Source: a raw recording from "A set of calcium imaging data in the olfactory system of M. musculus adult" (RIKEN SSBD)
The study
In vivo two-photon GCaMP imaging of the adult mouse olfactory system, from sensory neurons to mitral/tufted cells, comparing activity during different nasal airflows and odors at several dilutions.

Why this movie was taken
It is one of many recordings, in a series pairing two odor mixtures with continuous or periodic airflow; it was not chosen for what it shows and may be uneventful. It films mitral/tufted cells (dendrites in glomeruli, inferred) with GCaMP (variant not recorded; brighter when calcium rises). Odor, from the file label: amyl acetate + valeraldehyde 1:100000, proportions unknown. Airflow is continuous instead of sniff pulses (inferred); the odor may be pulsed. Stimulus times are not recorded; the first of six presentations is inferred at about 48 s from other sampled trials. Both panels show the same 509 x 24 µm strip. Top: fluorescence, lightly smoothed. Bottom: dF/F against the 41-46 s mean, 4 µm blur: black no change, red +30%, yellow +80%, white +150% or more, blue -25%, cyan -50%. 188 frames, 0.106 s apart, each the mean of 3 scans, cover 41.0-60.8 s of 315 s. No motion or bleaching correction.

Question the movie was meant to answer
Does mitral/tufted cell fluorescence change around the odor presentation under continuous airflow, and if so where and when?

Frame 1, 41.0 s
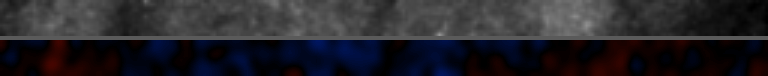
Mitral and tufted cells, the output neurons of the olfactory bulb, are being filmed, probably where their apical dendrites branch inside glomeruli. In the mouse, sensory axons expressing the same odorant receptor converge on a glomerulus and release glutamate onto these dendrites, while periglomerular and short-axon cells inhibit or reshape the response. GCaMP fluorescence rises when dendritic calcium does, through synaptic input and spikes. The strip crosses several bright patches of neuropil, tens of micrometres to well over 100 µm wide, separated by darker gaps. These patches are plausibly glomeruli, some perhaps merged, with the gaps being poorly labelled periglomerular zones or vessels; the dim end may be sparsely labelled or out of focus.

Normally each sniff delivers odor in a pulse and helps pace these cells. Continuous airflow should remove much of that rhythm, so the experiment asks whether a dilute ester-aldehyde mixture alone drives them, and in which glomeruli.

The cells now appear to be at rest, about 7 s before the inferred odor. Calcium signal sits slightly below its baseline mean through the middle patches and slightly above it in parts of the flanking ones. Such weak, patchy deviations could be spontaneous activity, but noise or slight tissue movement would look similar in one frame.

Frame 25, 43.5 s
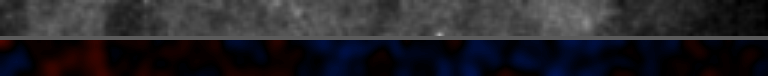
The mitral and tufted cells are probably spontaneously active before the inferred odor, with brief calcium rises in separate patches of dendritic neuropil rather than one shared rise. The brightest patch rises by about 9% at 41.8 s, dips below baseline by 42.3 s and rises again at 42.7 s. The clearest events then follow one another along the strip: the middle patch reaches about 12% at 42.8 s, its neighbour across the narrow gap about 12% at 42.9-43.0 s, and the brightest patch 9-10% at 43.2 s. By 43.5 s all three are back near baseline.

Because these rises fill whole patches and follow their borders, they look less like pixel noise, and their different timing argues against a common laser fluctuation. Dendrites sharing a glomerulus could rise together through common sensory input or local coupling. The sequence could be weak excitation passing between neighbours, or chance, and slight tissue movement remains possible. "At rest" in the first note was therefore too strong: the baseline fluctuates, so a brief, weak rise alone would not establish an odor response.

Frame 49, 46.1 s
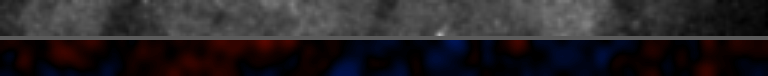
The mitral and tufted cells are still active patch by patch before the inferred odor, and one glomerulus-sized group now shows the clearest event so far. In the brightest patch, calcium is slightly below baseline at 44.4 s, rises across the whole patch at 44.8-44.9 s, by about 13% on average, and is below baseline again by 45.1 s. Other patches take separate turns at about 5%: the middle one, beside the narrow gap, at 44.4 s, and the broad one beside the wider gap at 45.2 s. The broad patch returns to baseline by 45.8 s before a rise of about 3% at 46.1 s.

The brightest patch's borders and a nearby bright spot stay in place, which weakens sideways movement as the cause, though a brief depth shift remains possible. So short a rise suggests a synchronized burst rather than sustained drive. In bulb slices, external tufted cells burst spontaneously and excite other cells of the same glomerulus; something similar may happen here. Airflow activating mechanosensitive sensory neurons could add drive.

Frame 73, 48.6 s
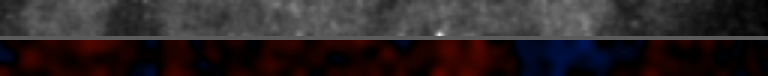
The mitral and tufted cells keep bursting glomerulus by glomerulus, and no odor response stands out yet around the inferred onset. The dendrites of the brightest patch fall about 7% below baseline at 47.8 s, rise by about 11% at 48.2 s and are below baseline again by 48.6 s. That timing is tempting, but the event resembles the 44.8 s burst in place, size and brevity, so chance is a sufficient explanation.

The clearest new information is functional. At 46.5 s the broad patch, roughly 80-90 µm wide, rises by about 5% while the middle one beside it dips by as much, with a sharp border inside neuropil that looks nearly continuous. These are probably two abutting glomeruli, each with its own synchronized dendrites; tissue movement would not easily produce such a border. The dips need not be inhibition, because the baseline mean includes bursts, so the troughs between them fall below it.

At 48.6 s the patch beside the brightest one rises by about 5%, with weaker rises farther away. Only persistence or repetition would suggest odor drive.

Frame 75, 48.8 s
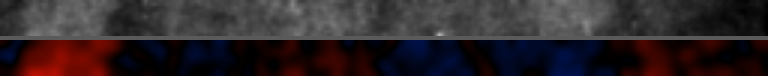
The mitral and tufted dendrites of the isolated patch beyond the wide dark gap fire abruptly together, giving the first plausible candidate for an odor response. Their calcium signal is slightly below baseline at 48.7 s and about 14% above it by 48.8 s across almost the whole patch, as strong as any earlier burst. A rise within one 0.1 s frame probably reflects a synchronized volley of input and spikes among dendrites of one glomerulus.

The separate patch toward the dim end also rises, by about 5%, which is small but larger than its usual fluctuation, so the two may share a drive. The other patches, including the brightest, sit near or below baseline, so a shared laser or airflow-driven change across the strip is unlikely; local depth movement is not excluded. The rise noted beside the brightest patch at 48.6 s has faded, so it was not sustained drive.

The rise comes about 0.8 s after the inferred onset, allowing time for odor delivery and sensory transduction. But earlier bursts also started this quickly, so one frame cannot separate odor drive from spontaneous activity.

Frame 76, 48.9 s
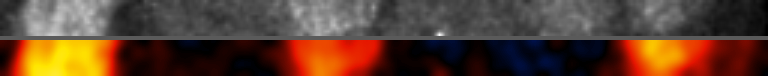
Mitral and tufted cells of at least three separate glomeruli are now strongly driven, very probably by the odor. Calcium in the isolated patch climbs from about 14% to 71% above baseline in one frame. The patch toward the dim end rises from about 5% to 53%, and a middle patch from about 4% to 38%, nearly 50% at its core. Each responding area is about 60 µm wide, the size of a small glomerulus. These rises are three to five times the largest earlier bursts and nearly simultaneous, so the 48.8 s rise now looks like response onset rather than another spontaneous burst.

The neuropil between them, including the brightest patch, stays within a few percent of baseline. This selectivity fits receptors that differ in sensitivity to the ester and aldehyde, and argues against shared movement or a general airflow effect. It also makes the brightest patch's 48.2 s burst probably spontaneous. The same three glomeruli respond at this time in three other recordings of the series, with either airflow pattern, as an odor response should. The isolated glomerulus's slight lead may reflect stronger or more sensitive input; persistence is untested.

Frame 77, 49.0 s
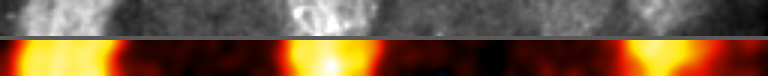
The odor-driven mitral and tufted dendrites are still loading with calcium, and the three responding glomeruli differ in pace. The middle glomerulus accelerates, from 38% to about 100% above baseline on average, reaching 150% at its hottest point. The isolated glomerulus, which led, gains about 30 points to roughly 100%, and the one toward the dim end gains as much, to about 85%. The isolated and dim-end rises are slowing together while the middle one, last to start, gains twice as much. The early lead therefore did not predict the larger rise, which weakens my suggestion that the lead reflected stronger input. The slowing could reflect feedback inhibition, adapting input or indicator saturation.

In the middle glomerulus, bright dendritic patches intensify around a dark spot that persists, as expected if calcium rises in the same processes rather than new tissue moving into focus.

The neuropil between the responders is now slightly above baseline, by about 2-7%. Its earlier dips have faded, so there is no sign yet of lateral suppression.

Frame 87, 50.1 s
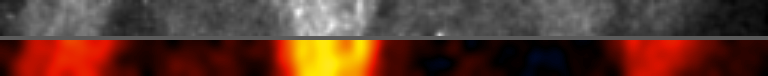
The odor drive to the three glomeruli lasts about a second but comes in two waves. Calcium in the middle glomerulus reaches 150% or more at its core by 49.2 s, the limit of the scale. All three sag at 49.4-49.5 s, the isolated one to about 60% and the dim-end one to about 42%. They recover together by 49.7-49.8 s, the middle one higher than before, then fall by 50.1 s to about 70% in the middle glomerulus and 25-30% in the other two. This could be the response ending or another trough.

The peaks are about 0.6 s apart. No such rhythm shows before the odor, which makes a breathing or airflow rhythm already running here less likely, whereas pulsed delivery or a rhythm set off by the response could pace all three. Separate bursting would not readily align them, and stable borders argue against movement.

The neuropil between the responders now joins weakly. The broad patch and the one beside the narrow gap rise by about 13%, the brightest by 17% at 49.2 s, each lagging the isolated glomerulus by 0.1-0.2 s. Scattered light from the responders should not lag, so weak odor input or spreading excitation is likelier. All are nearly back at baseline by 50.1 s; there is no lateral suppression.

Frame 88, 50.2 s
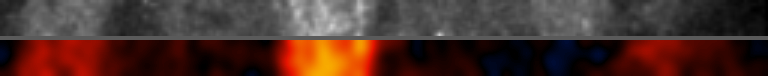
The mitral and tufted cells of all three responding glomeruli are losing calcium together, as if their shared drive has dropped sharply. In one frame the middle glomerulus falls from about 70% to 50% above baseline, the isolated one from 29% to 18%, and the dim-end one from 25% to 14%. The isolated glomerulus dims across almost its whole width, so the decline involves its dendrites as a group.

The isolated glomerulus is now well below its 49.4 s trough of roughly 60%, which favours the response ending over another wave of similar depth, though a rebound could still follow. Odor clearing, weaker sensory release and feedback inhibition could each reduce the drive. Calcium removal and GCaMP unbinding also shape the fall, so spiking may have dropped even faster.

The middle glomerulus keeps more of its signal, probably because it peaked higher. The weak rise in the neuropil between the responders has also gone, leaving the brightest patch within 1% of baseline; its scattered dips are too small to show lateral inhibition.

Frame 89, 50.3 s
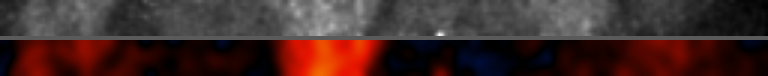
The mitral and tufted cells of all three glomeruli keep losing calcium, with no rebound yet, so the odor response still appears to be ending. The middle glomerulus falls from about 51% to 34% above baseline, while the isolated one and the one toward the dim end drop to 11-12%, within the range of the earlier spontaneous bursts.

The isolated glomerulus fades slightly unevenly, its centre at about 9% and its flanks at 13-16%. Its dendrites may differ in input or calcium clearance, but the difference is small.

Since 50.1 s the three glomeruli have lost similar fractions of their signal, between half and three fifths in 0.2 s. The middle one is brighter mainly because it started higher, so no lingering input is needed to explain it. So steady a fall fits drive that stopped for all three at nearly the same time, followed by calcium removal and GCaMP unbinding.

The few small dips lie mostly beside the brightest patch, which averages near baseline. They fit baseline fluctuation better than lateral inhibition.

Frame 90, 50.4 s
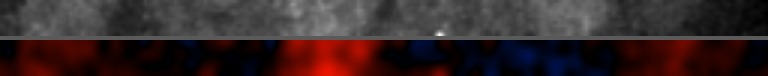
The mitral and tufted cells of the middle glomerulus continue the shared fall in calcium, from about 34% to 19% above baseline on average and from about 41% to 23% at the core. That is 44% of the remaining signal in one frame. The isolated glomerulus loses about the same fraction, from 12% to 7%, so the two still decay alike; since 50.0 s their calcium has halved about every 0.15-0.18 s. Nothing yet requires input that lingered in the middle glomerulus or inhibition directed at it.

The glomerulus toward the dim end slows, from 11% to about 8%, which may be a slow tail of residual calcium or weak drive.

The brightest patch averages about 3% below baseline, with specks between the isolated and middle glomeruli. Lateral inhibition could do this, but it was lower in ordinary pre-odor troughs, and a small depth shift is also possible; a shift of a few percent could not produce the middle glomerulus's drop.

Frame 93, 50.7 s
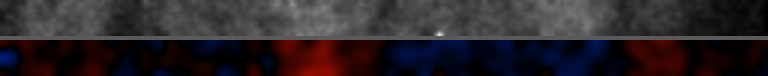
The odor response is nearly over, and the middle glomerulus's mitral and tufted cells have passed from a fast fall to a slow tail. Their core drops from about 23% to 16% above baseline by 50.5 s, then slowly to about 13%. The earlier halving time would have taken it to roughly 7%, so residual calcium, slow GCaMP unbinding or weak drive is sustaining the tail. The flank beside the narrow gap holds near 11-14% until 50.6 s, then drops to about 6% in one frame.

The isolated glomerulus breaks into weak patches within a few percent of baseline, while the one toward the dim end keeps about 7%, mostly in a narrower core.

Dips of about 3-4% spread through the neuropil between the middle and dim-end responders, including the brightest patch. They last about 0.3 s, but the brightest patch dipped as long and more deeply before the odor, for example at 45.7-46.0 s. Ordinary pauses between spontaneous bursts therefore explain them as well as lateral inhibition would; a small depth shift also remains possible.

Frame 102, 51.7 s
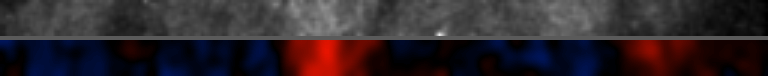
The middle glomerulus's mitral and tufted cells are being driven again, weakly, in a series of short bursts after the main odor response. Their core rises to about 21% above baseline at 50.8 s, falls to about 6% by 51.1 s, rises to 12-13% at 51.3-51.4 s, is near 5% at 51.5 s and then climbs in two frames to 25% at 51.7 s. Residual calcium or slow GCaMP unbinding cannot produce these climbs, so calcium is repeatedly entering the dendrites. The bursts come about 0.4 s apart. Network excitability left by the odor, traces of odor or spontaneous bursting are all possible.

The glomerulus toward the dim end keeps a tail of about 4-9% and brightens to about 10% at 51.7 s, but the isolated one falls about 4% below baseline. The three responders no longer move together, unlike during the main response, which argues against a full new wave of shared odor drive.

The brightest patch rises by about 7% at 50.8 s, then falls about 10% below baseline at 51.4 s and partly recovers. Fluctuating activity or brief inhibition fits better than steady lateral inhibition.

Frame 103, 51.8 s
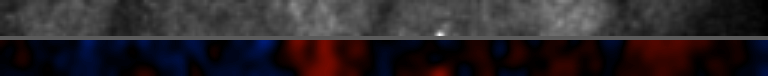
The middle glomerulus's mitral and tufted cells do not sustain their renewed excitation: calcium at the core halves in one frame, from about 25% to 12% above baseline, and its flanks fall to roughly 5%. The rise therefore looks like another brief, weak burst rather than the start of a new odor response.

The fall is about as fast as the two-frame climb and somewhat faster than the decay after the odor, when a halving took about 0.18 s. At this small size, frame-to-frame fluctuation can account for the difference. Stable borders argue against a sideways tissue shift, though a small depth shift cannot be excluded.

The brightest patch recovers from its dips to about 2% above baseline, further evidence against steady lateral inhibition. The dim-end glomerulus weakens to about 7% but spreads more evenly, and the isolated glomerulus stays slightly below baseline.

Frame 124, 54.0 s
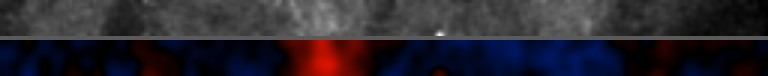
The middle glomerulus's mitral and tufted cells return to baseline and then fire again on their own. Their calcium reaches baseline by about 51.9-52.0 s and fluctuates within about 6% of it. Between 53.7 and 54.0 s it jumps to about 23% above baseline at the core, 15% over the whole glomerulus. Because the odor-response tail had gone, this is fresh calcium entry, similar in size to the 51.7 s rise and slightly above the largest pre-odor bursts.

The isolated glomerulus stays mostly 2-4% below baseline. It also falls below baseline after its response in the other sampled trials, so this may be weak post-odor suppression; in other mice, odor-activated glomeruli are suppressed after odor offset [PMC13066794]. The dim-end glomerulus holds about 4-7% until 52.7 s, then fades. Another shared wave of odor drive is therefore unlikely. An intrinsic burst fits best, perhaps in a network left more excitable by the odor, though residual odor could still reach this most responsive glomerulus.

The brightest patch lies about 7% below baseline during the burst, but it had already slipped below by 53.6 s, and it dipped 9% at 53.1 s with no burst. That weakens lateral inhibition from the middle glomerulus.

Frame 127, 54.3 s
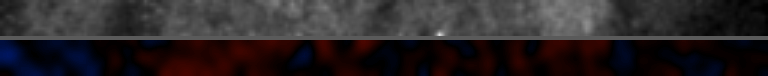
The middle glomerulus's mitral and tufted cells end their burst while other glomeruli take their turn, much as in the patchy activity before the odor. Core calcium stays near 21% above baseline at 54.1 s, spreading more evenly across the glomerulus, then falls to about 12% and nearly to baseline by 54.3 s. With no sustained plateau, a brief intrinsic burst still fits better than lingering odor drive.

The brightest patch reaches about 8% below baseline at 54.1 s, then swings to roughly 5% above it within one frame. The broad neuropil between the wide gap and the middle glomerulus rises by about 5% at 54.3 s, while the isolated glomerulus stays slightly below baseline.

Dips on both sides of the middle glomerulus lift as its burst fades, as release from lateral inhibition would predict. However, the brightest patch recovers while that burst is still visible, and independent spontaneous bursts could give the same sequence. The staggered recoveries make one strip-wide depth shift a poor sole explanation.

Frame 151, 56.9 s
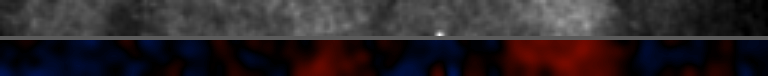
The brightest patch's mitral and tufted cells now have the longest spell of raised calcium seen there so far, then fire again, with no general odor wave. Their dendrites stay about 5-11% above baseline without a break from 54.6 to 55.6 s, peaking at 55.1 s, fall slightly below it at 55.7-56.6 s, and rise by about 11% at 56.9 s. The earlier bursts faded within about 0.4 s, so this is either a longer depolarization or closely repeated bursts.

The middle glomerulus dips 5-9% below baseline at 55.7-56.5 s, then its core rises to about 8% at 56.9 s alongside the brightest patch. This shared rise is the opposite of what suppression of the brightest patch by the middle glomerulus would predict; loosely timed spontaneous activity is a simpler explanation. In other work, strong lateral inhibition reached mitral and tufted cells from only about 5% of surrounding glomeruli [PMC6367436]. The neuropil between the two patches is mostly below baseline at 54.8-56.3 s and does not join the rise, and the isolated glomerulus is mostly low. That argues against a strip-wide shift, but inhibition remains unproven.

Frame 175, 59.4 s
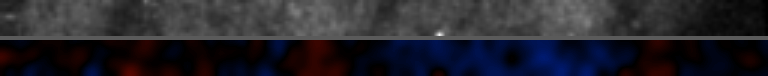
The mitral and tufted cells are back to patchy, apparently spontaneous bursting, with no new odor response. The brightest patch's rise at 56.9 s is gone by 57.1 s. The clearest event then starts next door: the patch between the narrow gap and the brightest one rises by about 9% at 57.8-58.0 s, its strongest rise since the odor. The brightest patch is already up by about 5% and peaks at roughly 12% at 58.2 s as its neighbour fades, then falls below baseline, to about -11%, between 58.5 and 59.4 s. The same order appeared at 42.9-43.2 s, so excitation may pass weakly between these two neighbours, though two cases could be chance.

The three odor responders no longer act together. The middle glomerulus rises by 5-7% at 57.2-57.5 s, fades by 57.7 s and rises only weakly later, while the isolated one stays slightly below or near baseline. The dim-end glomerulus rises by only 3-5% at 57.3-57.5 s and 58.9-59.1 s, when its brighter neighbour is below baseline. Mutual inhibition could produce this alternation, but so could independent bursts. Nothing now approaches the strength or synchrony of the odor response at 48.8-50.2 s.

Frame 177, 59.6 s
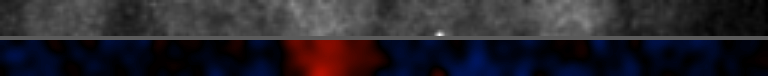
The middle glomerulus's mitral and tufted cells burst together again, without the two glomeruli that shared its odor response. At 59.4 s weak calcium elevation lies mainly in the core. By 59.5 s it reaches the flank beside the narrow gap, still only about 4%, and by 59.6 s nearly the whole glomerulus, roughly 65 µm wide, is raised, by about 12% on average and 17% at the core. The rise stops sharply at its border with the adjoining neuropil, which looks continuous with it. This fits dendrites of one glomerulus recruiting each other through shared input or local coupling, and is hard to explain by tissue movement.

The isolated and dim-end glomeruli are slightly below or near baseline, so an intrinsic burst remains likelier than renewed odor drive. The dim-end rise has faded by 59.5 s.

The brightest patch's dips become shallower as this burst grows, the opposite of what lateral inhibition from the middle glomerulus would predict, though delayed inhibition could still follow.

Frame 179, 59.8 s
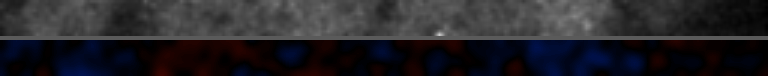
The middle glomerulus's mitral and tufted cells end their burst within about 0.2 s of its peak, so their shared excitation was brief and not a renewed odor response. Calcium falls to about 11% above baseline in the core and 6% in the flank toward the narrow gap at 59.7 s, then is patchy and near baseline by 59.8 s. The first step resembles the fractional loss after the odor response, so calcium removal and GCaMP unbinding could explain it; the second is faster, but baseline noise or a slight depth shift could account for the difference.

The brightest patch returns to baseline at 59.7 s, then dips by about 4% as the burst ends. Delayed lateral inhibition could do this, but the dip is within the patch's usual fluctuation, and the neuropil on the opposite side, toward the wide gap, rises by 1-3% at the same time. Independent fluctuations remain the simpler explanation. The isolated glomerulus stays slightly below baseline.

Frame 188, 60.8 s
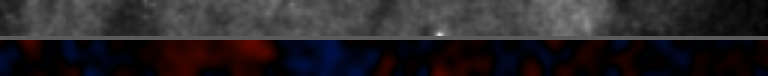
The mitral and tufted cells end this recording still bursting patch by patch, with no renewed odor response. The isolated glomerulus rises by about 4% and the brightest patch by about 3% at 60.2-60.3 s, but both fall near or below baseline by 60.5 s. Then the broad neuropil between the wide gap and the middle glomerulus takes over. It rises at 60.5 s and stays up through 60.8 s, averaging about 4-5% over about 80 µm.

The middle glomerulus is about 5% below baseline at 60.7-60.8 s, so the border between them is sharp, much like the one at 46.5 s. That recurrence strengthens the reading of abutting glomeruli with separately synchronized dendrites. Inhibition between them is possible, but the middle glomerulus already dips at 60.1-60.3 s, before its neighbour rises.

The 48.8-50.2 s response thus remains the only strong, shared event here, with its large rises confined to three glomeruli. Attributing it to odor still rests on inferred timing and one presentation in this clip; recurrence at later presentations would test it further.

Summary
Mitral and tufted cells receive glutamate from sensory axons on dendrites within glomeruli, where local interneurons reshape the input; GCaMP reports the resulting dendritic calcium. Before the inferred odor (41-48.7 s), glomerulus-sized patches of dendrites showed brief, staggered calcium rises of up to about 13%, probably spontaneous bursts. At 48.8 s the isolated glomerulus rose abruptly, with a small rise toward the dim end, and by 48.9 s both were strongly active and a middle glomerulus had joined them. The middle glomerulus reached 150% or more at its core by 49.2 s, and the others about 90-100%. All three sagged at 49.4-49.5 s, recovered by 49.7-49.8 s and then declined at similar rates, halving about every 0.15-0.2 s; a weak tail remained at 50.7 s. The neuropil between them, including the brightest resting patch, rose only weakly (about 13-17%), 0.1-0.2 s behind the isolated glomerulus. Weak patchy rises then resumed without the three responders acting together. The middle glomerulus burst again at 50.8, 51.3, 51.7, 54.0 and 59.6 s, by up to about 25% at its core, while the isolated one stayed about 2% below baseline until about 58 s. Patchy activity continued to 60.8 s.

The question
Yes for the change; its cause is inferred. Fluorescence rises strongly in three separate glomeruli: the isolated one, a middle one and one toward the dim end. Onset is at 48.8-48.9 s, about 0.8 s after the inferred odor time; the strong phase lasts until about 50.2 s, and the decline is visible at 50.3-50.7 s. The 48.9 s frame shows the selectivity best. A much weaker, later rise covers the neuropil between them at 49.1-50.0 s. Size, synchrony and sharp borders make tissue movement an unlikely main cause. The same three glomeruli respond within about 0.1-0.2 s of this time in three other recordings of the series, with either mixture label and either airflow, which makes odor very probable. Stimulus times are still not recorded, and there is no air-only trial. The periodic-airflow recordings show a 0.6 s rhythm in these glomeruli before odor that is absent here, so continuous flow does seem to remove the sniff rhythm.

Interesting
1. The three responders came in two waves about 0.6 s apart. No such rhythm is present here before the odor, and the other continuous-airflow recording shows the same two waves at the same delay from its onset. That favours something locked to the stimulus, such as pulsed odor, over breathing already under way; a rhythm started by the response is also possible. I am confident of the shared modulation, not of its cause. Recording respiration and odor concentration, then varying pulse rate, would separate these.

2. Abutting glomeruli burst separately, with sharp functional borders inside continuous-looking neuropil (46.5, 59.6 and 60.8 s). Fluctuations outside the response divide the strip into six blocks of roughly 60-85 µm, each synchronized within itself and nearly independent of most others. Local coupling or shared sensory input could synchronize each group. I am fairly confident of the borders. In anesthetized rats, blocking the olfactory nerve left spontaneous bulb activity largely unchanged [PMC3166066], which favours intrinsic or centrifugal drive; blocking sensory release or gap junctions here would test it.

3. The responders differ after the odor. The middle glomerulus bursts repeatedly for several seconds, while the isolated one sits slightly below baseline; the isolated glomerulus is also lowered in the three other recordings, more deeply with periodic airflow. In other mice, odor-activated glomeruli are suppressed after odor offset [PMC13066794]. Confidence is moderate for the suppression and low for raised excitability in the middle glomerulus, since other patches also burst. Comparing all six presentations with blank trials and measured odor clearance would test both.

